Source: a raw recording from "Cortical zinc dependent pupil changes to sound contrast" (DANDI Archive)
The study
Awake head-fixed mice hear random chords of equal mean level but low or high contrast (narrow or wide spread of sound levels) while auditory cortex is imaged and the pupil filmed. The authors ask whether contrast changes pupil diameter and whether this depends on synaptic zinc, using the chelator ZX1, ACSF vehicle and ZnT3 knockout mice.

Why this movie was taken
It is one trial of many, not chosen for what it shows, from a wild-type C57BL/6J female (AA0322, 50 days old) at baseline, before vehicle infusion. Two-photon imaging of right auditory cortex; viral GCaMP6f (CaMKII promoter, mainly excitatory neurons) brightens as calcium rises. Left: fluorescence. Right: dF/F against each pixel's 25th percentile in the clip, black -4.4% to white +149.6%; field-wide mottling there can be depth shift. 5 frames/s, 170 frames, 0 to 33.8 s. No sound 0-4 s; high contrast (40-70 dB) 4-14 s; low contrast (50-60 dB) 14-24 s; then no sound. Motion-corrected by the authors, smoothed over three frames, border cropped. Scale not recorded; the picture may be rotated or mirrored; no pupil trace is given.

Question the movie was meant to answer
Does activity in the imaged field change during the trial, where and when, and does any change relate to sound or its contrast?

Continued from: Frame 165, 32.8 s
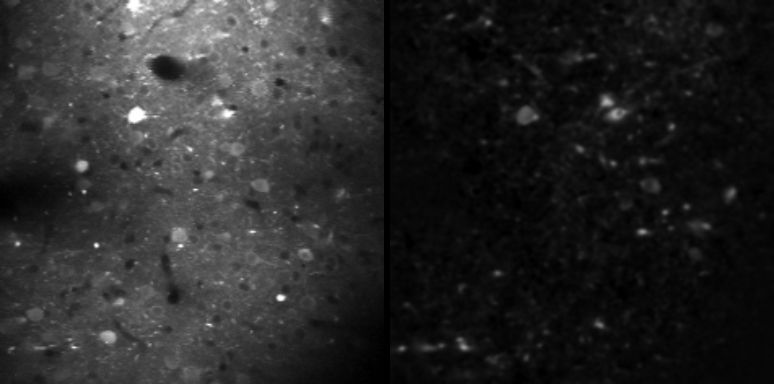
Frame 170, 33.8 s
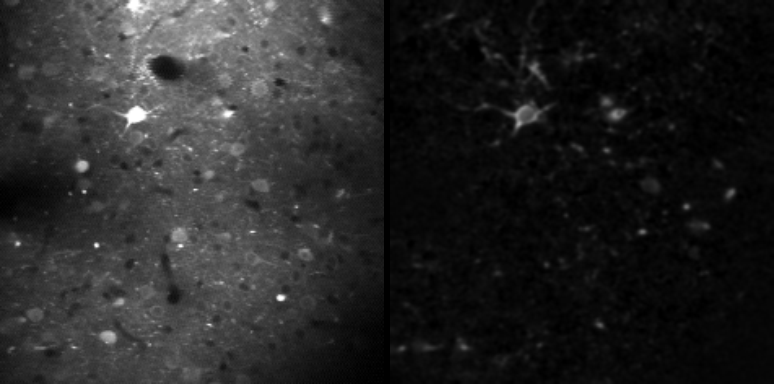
The large neuron beside the vessel fires again, more than 9 s after the chords ended. Its dendrites emerge faintly at 33.4 s, are clear by 33.6 s and are strongest at 33.8 s, as the rim of the soma brightens. Fresh spikes are probably spreading back into the dendrites. The soma's interior already sits at the recording ceiling, so its apparent lack of change there says nothing about whether calcium has reached the nucleus. Branched processes near the vessel strengthen on the same schedule and may belong to this cell, though gaps leave that unproven. Neighbouring somata dim slowly or hold steady, so a depth shift is unlikely to be the main cause. The compact structure that rose at 32.6 s fades after 33.0 s.

This neuron took in calcium in much the same way during low contrast and after sound offset, so its bursts need no acoustic trigger. Across the trial, activity stays sparse and staggered. The paired rises at sound onset remain the best candidate response, although both of those cells also took in calcium again during unchanged sound, and one trial cannot isolate an effect of contrast.

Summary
Excitatory auditory cortical neurons turn synaptic input into spikes. Spikes admit calcium through voltage-gated channels, and GCaMP6f reports it before pumps and buffers clear it. Throughout the movie this activity was sparse and passed between small sets of cells.

In silence, one neuron with signal in its dendrites recovered between 1.2 and 2.4 s as a distant neuron rose. At 4.0-4.2 s, as high-contrast chords began, two neurons brightened together. One faded soon but fired again, more strongly, near 20.4 s. The other took in calcium in repeated bouts, peaking near 6.2, 8.0, 13.2, 15.2, 16.6 and 22.8 s. Two others fired in turn near 10.0 and 10.6 s. During low contrast, a neuron beside the vessel lit up at 15.6-16.0 s. Three separate dendritic arbors took in calcium near 24.2, 26.2 and 28.2 s, the second of them again at 29.2 s, and individual neurons fired near 25.4, 30.4, 31.6 and 33.6 s, mostly well after sound ended. Dendrites usually faded before somata. Dark unlabelled cells kept their contrast throughout, so large depth shifts are unlikely, though small ones may have altered the finest processes; the field-wide brightening at 31.2-32.8 s looks more like neuropil calcium.

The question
Partly. Activity clearly changes in individual neurons and dendrites, but its link to sound is weak and an effect of contrast is not shown. The best candidate sound response is the paired rise at 4.0-4.8 s, within a frame of onset, yet both cells took in calcium again during unchanged sound. Around the switch at 14.0 s there was no field-wide response: one soma was already raised at 13.6 s, and the onset neuron's next small rise began 0.6-0.8 s after the switch, following a larger one before it. In another wild-type mouse hearing low and then high contrast, many sites rose together at sound onset and at the switch, so such responses can be seen when they occur. The arbor event at 24.0-24.2 s started within about a frame of sound ending and could be an offset response, but similar arbor events occurred later in silence.

Overall activity was highest in the first 3 s, lowest about 5-8 s, and recovered gradually from about 18 s. Its fall began in silence, before the chords, so spontaneous change, arousal or slow drift may explain it better than suppression by sound. Contrast order is fixed within this trial, so adaptation and elapsed time cannot be separated from contrast. Pupil and zinc effects cannot be judged.

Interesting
1. The onset neuron stayed bright for about 15 s because its calcium rose again several times, not because one burst cleared slowly. Its dF/F is cut off at the top of the scale and hides this, but its raw fluorescence shows it. Confidence is high for the repeated rises and moderate that spikes caused them. Cell-attached recording during imaging, with the same chord sequence repeated, would show whether particular chords drive the bouts.

2. Several filled, bright somata kept almost constant fluorescence, with little dF/F, from 0.0 to 33.8 s. They could have high sensor expression, nuclear sensor or raised resting calcium, and may be stressed. Those below the recording ceiling really are steady; in the brightest, including the large neuron beside the vessel after 25.4 s, the ceiling would hide changes. The cause is uncertain. A co-expressed red reference, lower laser power, lifetime imaging and histology could separate these.

3. Branches brightened together around compact spots at three sites near 24.2, 26.2 and 28.2 s, and one repeated almost the same pattern at 29.4 s. These may be apical trunks of deeper neurons carrying back-propagating spikes or dendritic calcium events; in layer 5 of visual cortex, tuft branches share calcium transients that are tightly coupled to trunk and soma (PMC6974354). Confidence is good for shared calcium, low for its origin. Sparse labelling with simultaneous multi-plane imaging would trace each trunk and show whether its soma fired first.

